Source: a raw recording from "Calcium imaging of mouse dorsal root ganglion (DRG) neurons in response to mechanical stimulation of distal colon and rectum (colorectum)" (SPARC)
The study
The authors image whole DRGs, still connected to the colorectum ex vivo in warm Krebs solution, to find which sensory neurons respond to colorectal distension, mucosal shear and chemicals, and where they lie in thoracolumbar and lumbosacral ganglia.

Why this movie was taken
It is one of many routine recordings, not chosen for its content. It shows the T12 DRG of a male mouse, 20.7 weeks, zymosan group (treatment not detailed). VGLUT2 sensory neurons express GCaMP6f (brighter when calcium rises). The file name indicates mucosal shear, fluid flow along the colorectal lining (20-30 ml/min in the record); onset times are not recorded. "Lyr2" may mean a second focal layer (unsure). Widefield; 175 frames, 0 to 34.8 s, one in 12 of 2100 kept, so brief events can be missed. Scale unknown. Top: fluorescence as deposited, reduced in size. Bottom: aligned field, each spot's rise over baseline relative to its surroundings (black none, white 4%), lightly smoothed; it hides field-wide changes, and movement, focus shifts, debris or dust can light it up. Few DRG neurons serve the colon.

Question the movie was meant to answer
Does any neuron in this ganglion change its calcium signal during the recording, and if so where and when?

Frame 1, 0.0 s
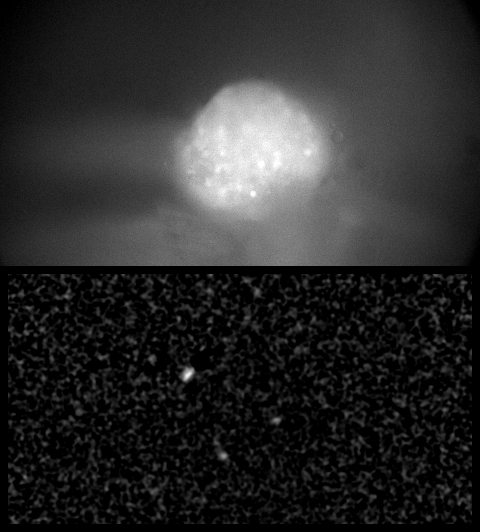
The T12 ganglion is a packed cluster of sensory neuron cell bodies, each wrapped by satellite glia, with axons running out to peripheral tissue and in to the spinal cord. Some thoracolumbar neurons reach the colorectum through the splanchnic nerves. When fluid shear deforms their endings, mechanically gated channels can depolarize the terminal. If spikes invade the soma, voltage-gated calcium channels open and GCaMP6f brightens, typically rising within a fraction of a second and decaying more slowly. The movie asks which VGLUT2 neurons, probably very few, do this; zymosan might have altered their sensitivity.

At the start, most of the ganglion sits at baseline. Its overall glow is resting and out-of-focus GCaMP6f, and the brighter somata probably differ in expression, resting calcium or depth, so brightness alone does not mean firing. Three places already stand above baseline: a strong one at the ganglion's upper margin and two weaker ones within it, toward the lower left and right of centre. The inner two could be neurons with raised calcium, either spontaneously active or already stimulated. The marginal one, at a steep tissue edge beside a dark patch, could equally be movement or debris. Only their time courses can separate these.

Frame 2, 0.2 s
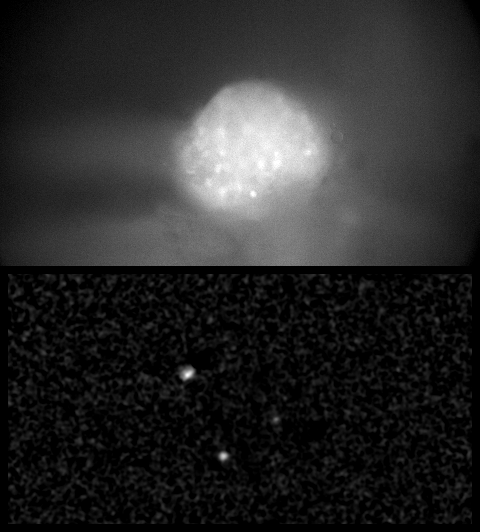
The lower-left neuron candidate stays above baseline and may be gaining calcium. Its signal is stronger and has condensed into a compact, round spot, as expected if one soma is filling with calcium after spikes invade it. GCaMP6f can rise this quickly, but the step is small and rests on two frames, and the background noise also changed between them, so a slight focus shift could do the same.

The candidate right of centre is fainter, so the two did not rise together. It could be a neuron clearing calcium after earlier firing, but the drop is close to the noise.

The spot at the ganglion's upper-left margin persists and looks rounder, still beside a dark patch. That pairing of gain and loss keeps tissue movement or debris as likely as a neuron. No new cell has joined, so nothing yet marks a shear response.

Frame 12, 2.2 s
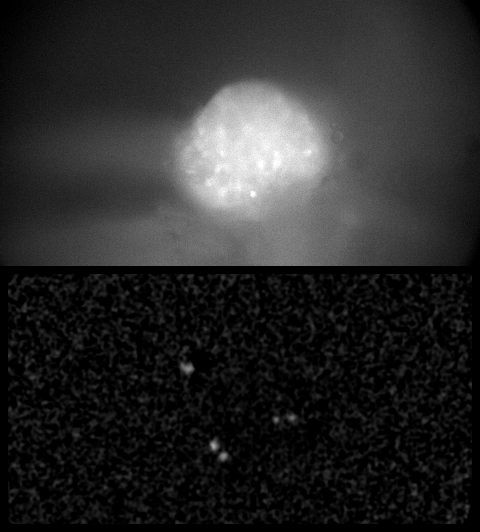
Two more neurons have probably begun to take in calcium, each beside a cell that was already raised. Next to the lower-left neuron, a second soma shows a faint signal by 1.2 s and then a clear jump between 1.8 and 2.2 s, as expected if one or a few early spikes were followed by a stronger burst. Right of centre, a second spot appears beside the first at about 1.6 s and persists. These staggered onsets at fixed, round, soma-like sites favour separate neuronal firing over a single tissue shift, although local movement remains possible.

The original lower-left neuron has dimmed over about a second, consistent with pumps and buffers clearing calcium after its firing stops or slows. Its right-of-centre counterpart has not kept fading, so my suggestion that it was clearing calcium looks wrong.

The marginal spot weakens and shifts along the edge with its dark patch, which strengthens the case for movement or drifting debris. Shear could be recruiting these neurons, but spontaneous firing fits equally well without the flow onset.

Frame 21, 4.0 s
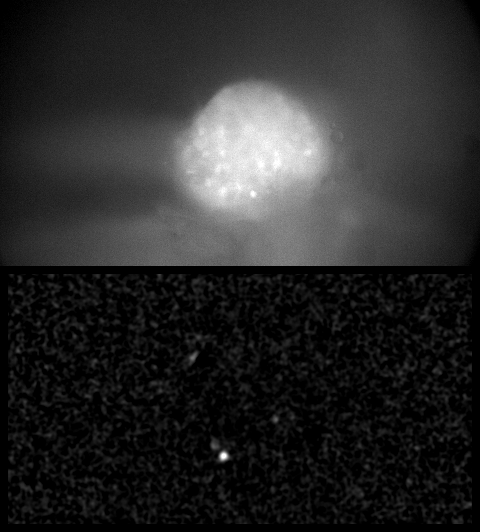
The original lower-left neuron, raised since the start, takes in calcium again and becomes the most active cell in view. After dipping to about 2% above baseline it turns upward at about 2.8 s and climbs smoothly to about 5% by 4.0 s, staying a fixed, round, soma-sized spot. The likely cause is renewed or faster firing, with each spike's calcium entry adding to the last before pumps and buffers can clear it.

Its neighbour does the opposite. That second soma peaks near 4% at 2.6 to 2.8 s, then falls by more than half by 4.0 s, as after a short burst followed by clearance. The two sites keep their places and the ganglion itself holds still, so opposite changes point to two neurons rather than tissue shift. Neurons and satellite glia in these ganglia can influence one another through purinergic signals and gap junctions (PMC4602093), but nothing here shows that.

Right of centre, the second cell loses about half its signal, while the first changes little. The marginal signal becomes a shifting streak, so movement or debris is now the better reading. A shear response remains unproven.

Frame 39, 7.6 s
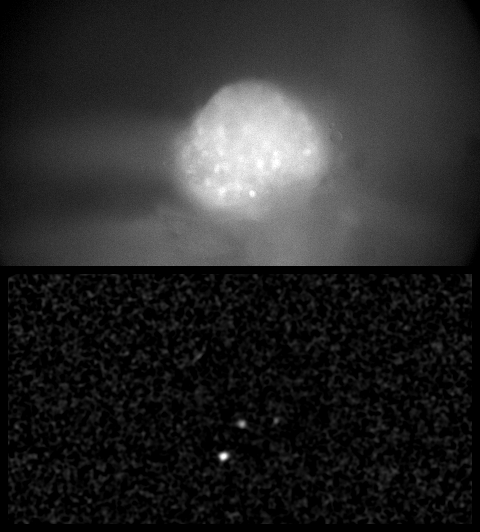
A further neuron near the centre of the ganglion, between the lower-left cell and the right-of-centre pair, is probably starting to fire. Its soma rises faintly from about 5.4 s, reaches about 2% at 6.2 s, falls back by 6.6 to 7.0 s, then rises clearly to about 3% by 7.6 s. A few spikes followed by a stronger burst would fit.

The original lower-left neuron reaches its maximum, about 6% above baseline near 5.4 s, stays close to it to about 6.8 s and then begins to ease. Calcium held this high for seconds probably needs continued spiking to offset pumping and buffering, as in a slowly adapting or tonically active afferent. Its neighbour is back at baseline by about 5.0 s, so that cell's signal was transient.

The ganglion also shifts sideways between about 4.8 and 6.0 s, by less than 1% of its width. The bright resting somata show no matching step, so this shift does not explain the central cell's later peak. Right of centre, the second cell recovers slightly near 5 s and fades out by about 7.4 s, while the first stays weakly raised. The marginal signal thins to a faint line, further favouring movement. Whether shear drives the activity is still unknown.

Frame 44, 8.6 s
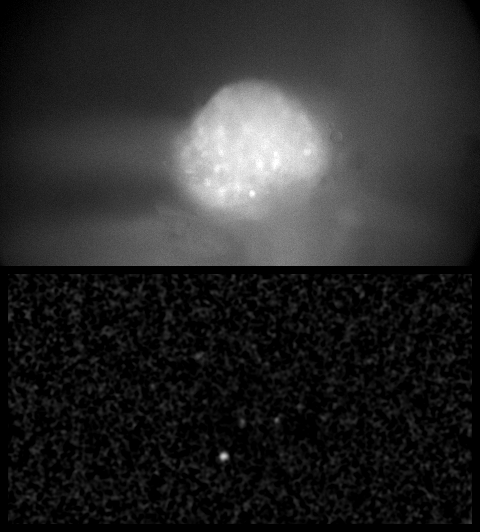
Two active neurons are now losing calcium, and no clear new one has joined. The central neuron peaks at 7.6 to 7.8 s and then loses about 60% of its signal by 8.6 s, leaving a faint trace. This quick rise and slower fall at a fixed soma-sized spot looks like a short burst followed by clearance, as pumps and buffers remove calcium faster than new spikes bring it in.

The original lower-left neuron also dims, more gradually, from about 5% to a little over 3% above baseline, and remains the most active cell. Its decline had already begun at about 7 s, so its firing has probably slowed rather than stopped.

The two declines overlap, which could reflect a shared drop in drive. The ganglion holds still and equally sharp here, and the weak right-of-centre neuron stays roughly steady, so movement or loss of focus is an unlikely cause. Without the flow timing, the decline cannot be tied to shear ending. The marginal signal stays faint and changeable, still best read as movement.

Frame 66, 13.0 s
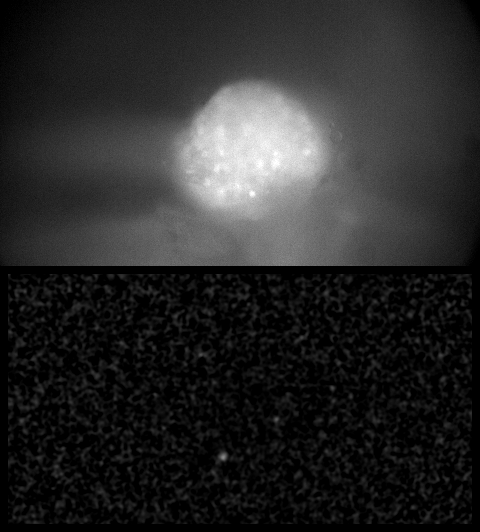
The ganglion is quietening, with the original lower-left neuron the only one still strongly raised. Its calcium falls to about 2% above baseline by 10 to 11 s, recovers to about 3% at 11.2 to 12.2 s, then declines again to about 1.5% by 13.0 s. The recovery is about three times the frame-to-frame variation, so the cell probably fired some extra spikes. A decline this slow and incomplete suggests continued occasional firing, each spike topping up calcium as pumps remove it. Mitochondria could also contribute: in dissociated DRG neurons, a shoulder on the falling phase of a calcium transient has been attributed to mitochondrial buffering (PMC3481352).

The central neuron is back in the background by about 9.6 s and stays there, which supports one main burst after its smaller early rise. The weak right-of-centre neuron persists at much the same level and the ganglion does not move, so the main cell's decline is unlikely to be focus loss. No new neuron joins. The fall could be adaptation, weaker shear or waning spontaneous firing.

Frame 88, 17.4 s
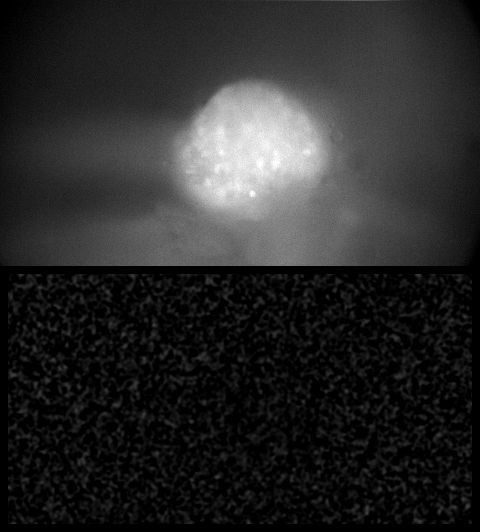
The ganglion falls nearly silent, as the original lower-left neuron gives up most of its remaining calcium. Its signal falls from about 1.5% above baseline at 13.0 s to a trace by 13.8 s, and from about 14.4 s only a faint residue flickers close to the noise. Its spiking has probably stopped or become rare, letting pumps and buffers clear calcium with little new entry. From the end of the earlier recovery this decline takes about 2 s. That pace favours continued firing as the source of the tail, although a slow mitochondrial contribution to the residue remains possible.

The weak right-of-centre neuron has no distinct end. It sags gradually and is close to the noise by 16 to 17 s, which is more like very slow clearance than a transient. The ganglion holds its position throughout, so neither ending is a shift. Many somata remain bright in the fluorescence, which supports reading that brightness as resting signal rather than firing.

The marginal signal flickers in and out, still best read as movement. The quiet could follow the end of shear, adaptation or a lapse in spontaneous firing.

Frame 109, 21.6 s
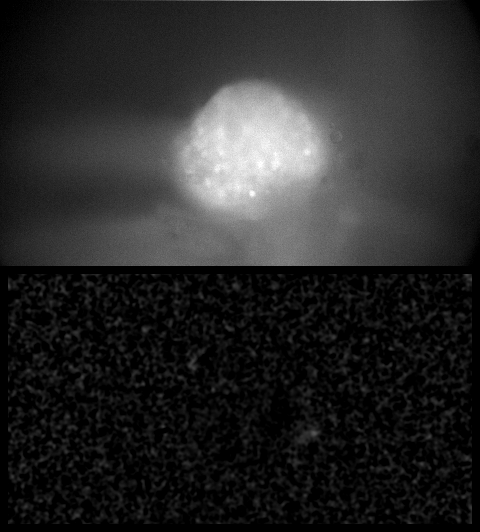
Two weak signals break the quiet. The original lower-left neuron brightens again at 17.6 to 18.0 s, by about 1% at most, as a compact spot at its old site, and has faded by about 19 s. A few spikes would explain so brief and small a rise.

A new neuron near the ganglion's lower right margin, beside a soma with bright resting fluorescence, then probably takes in calcium. Its signal is established by about 19.4 s, stays at 1 to 2% above baseline and holds one place to 21.6 s, most compact from 20.2 to 21.2 s and little wider than the other active somata. It lies well away from the right-of-centre pair, so it is a different cell. The ganglion does not shift during these seconds, which favours low-rate firing over movement.

By 21.6 s weaker signal extends inward from this cell, with a darkened area beside it, and a faint streak returns at the upper left margin. One soma filling with calcium should not spread this way, so a second, blurred source or a small depth change may be joining it. The central neuron stays at baseline. Renewed shear could drive this, but nothing here shows it.

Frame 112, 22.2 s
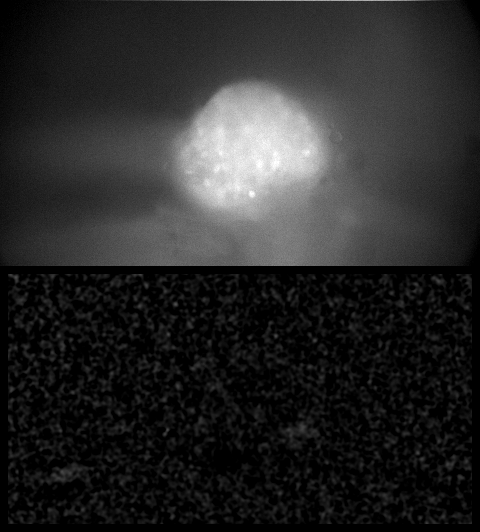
The ganglion begins to be displaced at about 22.0 s, just after the signal near its lower right margin has broadened. The compact cell there is still about 1.4% above baseline at 21.8 s, and by 21.8 to 22.0 s a wider patch lies inward of it, beside a deepening dark area. That broadening starts before any sideways shift can be detected, so sideways movement alone does not explain it. A deeper, blurred neuron joining in or a slight change in depth could. By 22.2 s the patch is weaker and the compact cell is fading, consistent with calcium clearance or with displacement hiding it.

Other signs of disturbance gather by 22.2 s: a broad smear appears well outside the ganglion to its lower left, where no somata are visible, and a darkened area lies near the ganglion's lower margin. The upper left streak peaks at 21.8 s and is gone by 22.2 s. Gut contraction or flow tugging on the attached nerve could cause the shift, but that is a guess. The earlier active neurons stay at baseline.

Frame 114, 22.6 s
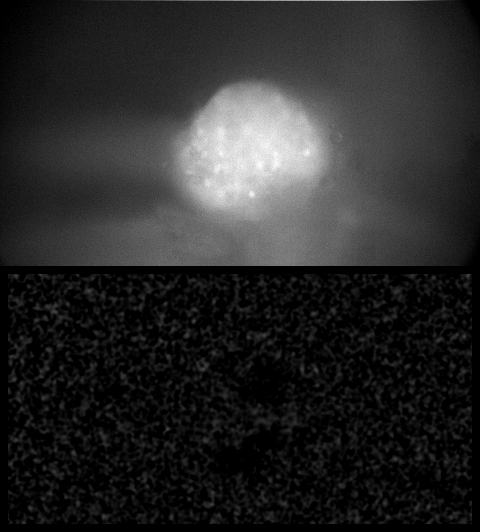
The ganglion makes a brief excursion, and none of its neurons shows convincing new firing. It is displaced by about 0.8% of its own width at 22.4 s and is already halfway back at 22.6 s, with its somata softer in both frames. The lower right patch breaks up by 22.4 s and leaves only a faint haze nearer the ganglion's centre at 22.6 s, so nothing can be said about firing there while the tissue moves.

The larger change is a loss of signal. A dark area near the ganglion's lower margin grows by 22.4 s and then reshapes, while a second appears in its upper central part by 22.6 s. Each is broader than a single soma, and these neurons were already quiet, so a shared drop in calcium across so many cells within 0.2 to 0.4 s is unlikely. The very bright lower soma, steady until now, also loses about 2.5% against its surroundings, as blur would cause. Tilt or depth change is the better explanation. The smear outside the ganglion fades over the same interval, as a passing disturbance would. While this lasts, a weak calcium rise in a darkened region could be hidden.

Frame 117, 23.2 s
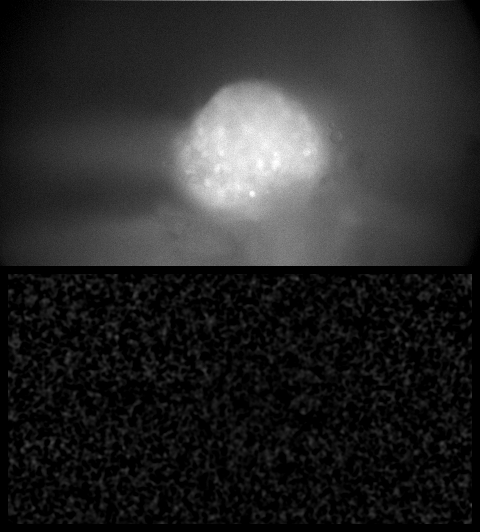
The ganglion settles back into place and its neurons are again quiet at this sensitivity. The dark area near the lower margin has largely gone by 22.8 s, while the upper central one deepens at 22.8 s, weakens at 23.0 s and is lost by 23.2 s. That loss and return, across an area wider than one soma and within about half a second, fits tissue tilting or shifting in depth and then relaxing. Many neurons dropping below resting calcium and recovering together would be a far less likely cause.

A few faint spots appear in the lower central ganglion at 22.8 to 23.0 s, beside the darkened tissue, and vanish with it. They are probably edges of displaced somata, although one or two spikes cannot be excluded. Even with the disturbance over, the earlier active neurons show no raised calcium, so the movement was not followed by visible renewed firing in them.

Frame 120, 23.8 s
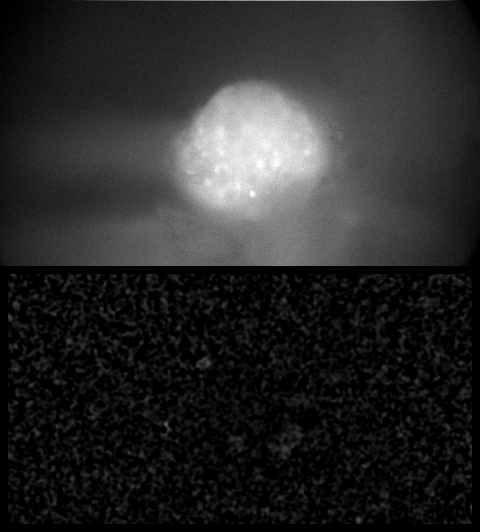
The ganglion stays at rest after its excursion, and no neuron shows convincing new firing. Faint signals emerge almost together by 23.6 s and strengthen slightly by 23.8 s: a small ring-like spot at the upper left margin, a thin forked mark just off the left margin, and a diffuse patch near the lower right margin. The first two lie outside or at the very edge of the tissue, where drifting debris, a loose wisp of tissue or dust would show, and the forked shape is unlike a soma filling with calcium.

The lower right patch returns close to where it appeared before the disturbance, inward of the small cell that was active there. It is again broader than one cell and beside a darkened area. The somata keep their positions and sharpness, so another sideways shift is not the cause. A deeper, blurred neuron starting to fire would fit, as would a slight depth change confined to this region. The earlier active lower-left and central neurons stay at baseline.

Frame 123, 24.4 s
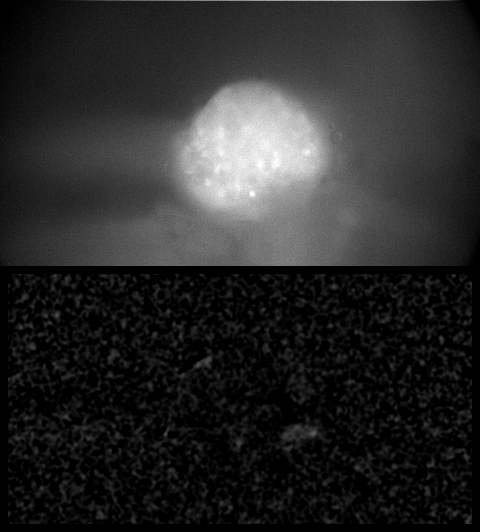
The small lower right neuron is probably firing again. A compact point brightens at the outer end of the broad patch at 24.2 to 24.4 s, reaching about 1.6% above baseline at the same site where a soma-sized signal held from 19.4 to 21.6 s. Brightening twice at one fixed place is what a neuron should do. The broad patch strengthens inward of it, so the apparent outward slide is better read as two neighbouring sources changing in strength, one compact and one blurred, than as one patch moving. The ganglion itself holds still within a small fraction of a cell's width.

The upper left ring-like spot stretches into an oblique streak along the tissue edge, ruling out a simple round soma there, while the forked mark thins. A weak haze brightens outside the ganglion to its left, where no somata lie, so stray light or something in the bath is also changing and could colour the broad patch.

A faint spot in the lower central ganglion persists near the noise, possibly a weakly active neuron. The original lower-left cell remains quiet.

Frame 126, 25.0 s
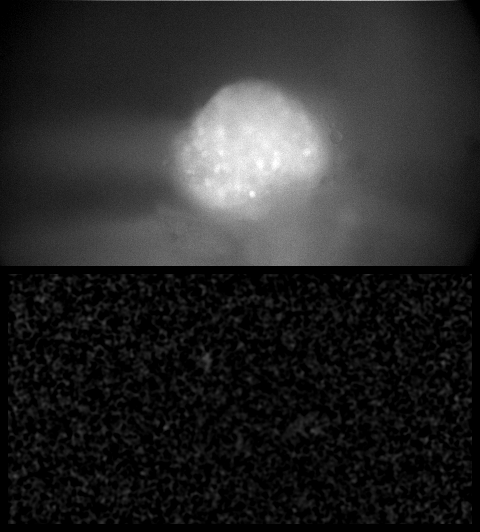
The small lower right neuron is probably clearing calcium. Its compact signal holds near 1.5% to 24.6 s, is little lower at 24.8 s and falls to about 0.9% by 25.0 s, in place, as a few spikes followed by pumping and buffering would give. The broad patch inward of it holds to 24.6 s and is only a diffuse haze at 25.0 s.

The darkened tissue beside the patch and the haze outside the ganglion to its left recede over the same interval. That joint fade suggests some change in depth or stray light as well, yet the ganglion neither shifts nor sharpens as it happens, so tissue relaxing back into place is not supported.

The upper left streak shortens into a compact wedge by 24.6 to 24.8 s and then weakens, still changing shape as a loose edge or debris would. The faint lower central spot sinks toward the noise, and the earlier lower-left neurons remain quiet.

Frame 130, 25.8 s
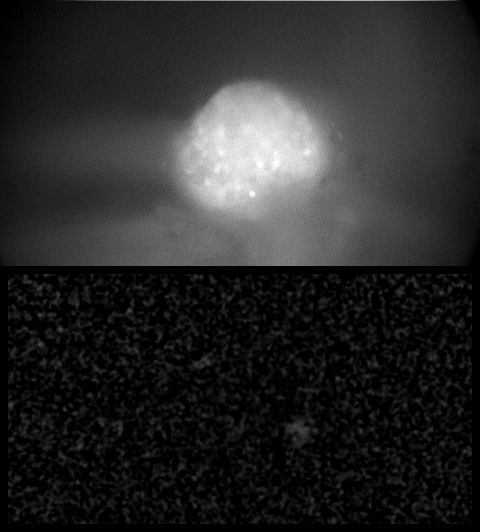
A deeper neuron is possibly taking in calcium near the lower right margin, while the ganglion stays at rest. The broad haze there fades further by 25.2 s, then gathers into a rounder patch by 25.4 s that strengthens modestly and holds through 25.8 s. Sustained brightening in one place over about 0.4 s is soma-like, and renewed spiking in a neuron below focus could give a blurred signal like this. The patch lies inward of the small compact cell, which is now quieter, so it is probably a separate source.

Against that, the patch covers several times the area of the sharply focused somata and has darkened tissue beside it. The upper left signal turns from a wedge into an oblique streak over the same interval, and a weak haze flickers outside the ganglion to its left. The somata neither move nor soften, however, so a sideways shift or general focus loss is not the reason. The earlier lower-left and central neurons stay at baseline, so there is no visible renewed response in them.

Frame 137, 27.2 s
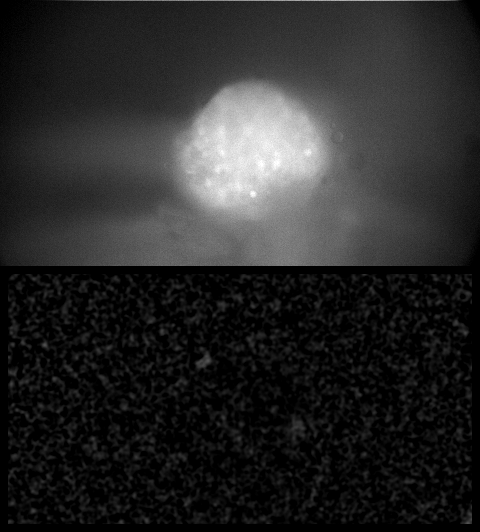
The deeper lower right source keeps its signal until the ganglion moves. It holds at one place to about 26.8 s while the ganglion stays still, the upper left edge signal sinks into the noise by 26.4 s and the haze outside the ganglion is no longer distinct. About 1.5 s of steady signal without tissue shift makes low-rate spiking in one or more out-of-focus somata more likely than before.

The whole ganglion then steps sideways between 26.8 and 27.2 s, by a little over 0.5% of its width, and does not return. The patch narrows and dims at 27.0 to 27.2 s in step with this, so the dimming cannot be read as calcium clearance. The upper left signal returns from 26.8 s and becomes a compact wedge by 27.2 s, as a displaced edge or debris would. The patch never sharpens into a single soma, so a local depth change remains possible. The earlier lower-left and central neurons stay at baseline.

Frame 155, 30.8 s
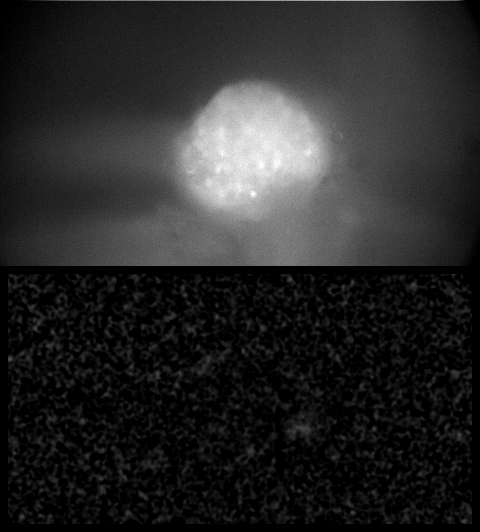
The deeper tissue near the ganglion's lower right margin keeps a weak raised signal, but no neuron gives a clear new calcium transient. The patch wavers, somewhat stronger at 28.4 s, weak at 29.0 s, then gradually firmer from 29.6 to 30.8 s, always broad and soft-edged. The ganglion holds the position it stepped to by 27.2 s, which is the position it had in the first 5 s, when this region showed no such signal. A lasting sideways shift is therefore not the source.

Persistence near one site would suit an out-of-focus neuron firing slowly and irregularly, or several blurred cells. The somata are very slightly softer than at the start, so a small depth change bringing brighter resting tissue into this region remains possible. The surroundings of the ganglion also dim by about 2% from 29.4 s while the ganglion changes less, so stray light is changing too. The upper left edge signal changes from wedge to ring to streak over these seconds, still unlike a soma.

The earlier lower-left and central neurons stay at baseline. If shear is flowing now, it is not visibly re-engaging them.

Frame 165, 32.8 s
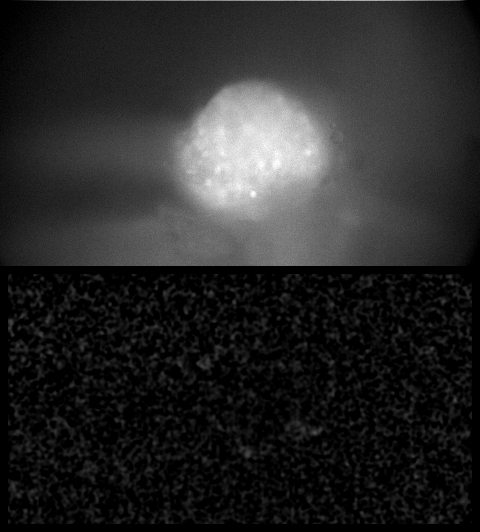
A neuron near the lower right margin probably fires a short burst. The patch is diffuse at 31.2 to 31.4 s, then a compact, brighter spot rises within about 0.4 s to nearly 2% above baseline at 31.8 s, holds to 32.0 s and fades by 32.6 s. That fast rise and slower fall fit a few spikes followed by calcium clearance. The ganglion holds still, the upper left edge signal is weak during the rise, and the same site lights up strongly as a compact soma in a distension recording of this focal layer, so it is very likely a real cell. The patch ends stretched toward the margin because the small outer cell, active twice before, brightens again at 32.8 s at its old site.

A faint spot in the lower central ganglion flickers near 30.8 s, is distinct from the noise by 32.4 s and persists at 32.8 s. It lies close to a very bright soma, but that soma neither moves nor changes, so a neuron starting to fire is the better reading. The earlier lower-left and central neurons remain quiet.

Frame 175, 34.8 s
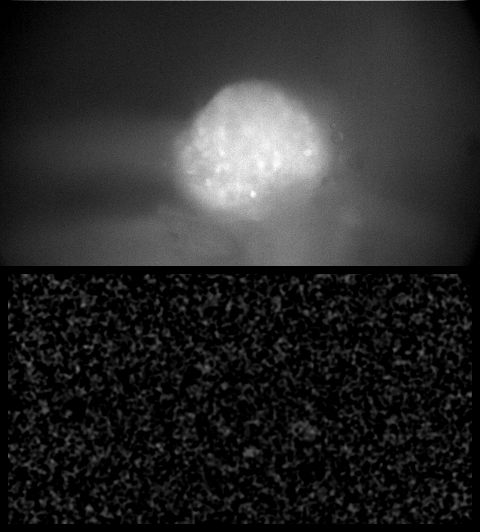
One neuron in the lower central ganglion is probably firing as the recording ends. Its signal climbs unevenly at one site from about 0.7% above baseline at 33.0 s to about 2% at 34.4 s, and stays there at 34.6 to 34.8 s although the background is noisier. So slow a climb suggests repeated spikes adding calcium rather than one burst. The neighbouring very bright soma holds its brightness and place, and in the first 5 s, with the ganglion in the same position, this site showed nothing, so displacement is an unlikely cause. The site also brightens in a distension recording of this focal layer, as a real cell would. The lower right sources stay weakly raised, while the upper left edge signal rises at 33.2 to 33.4 s and sinks by 33.8 s, so their time courses still differ.

The original lower-left cell and the central neuron stay at baseline. The clearest calcium changes therefore remain those before about 15 s, led by the original lower-left neuron, with smaller ones later at the lower right and here. Without the flow timing none can be assigned to colorectal shear.

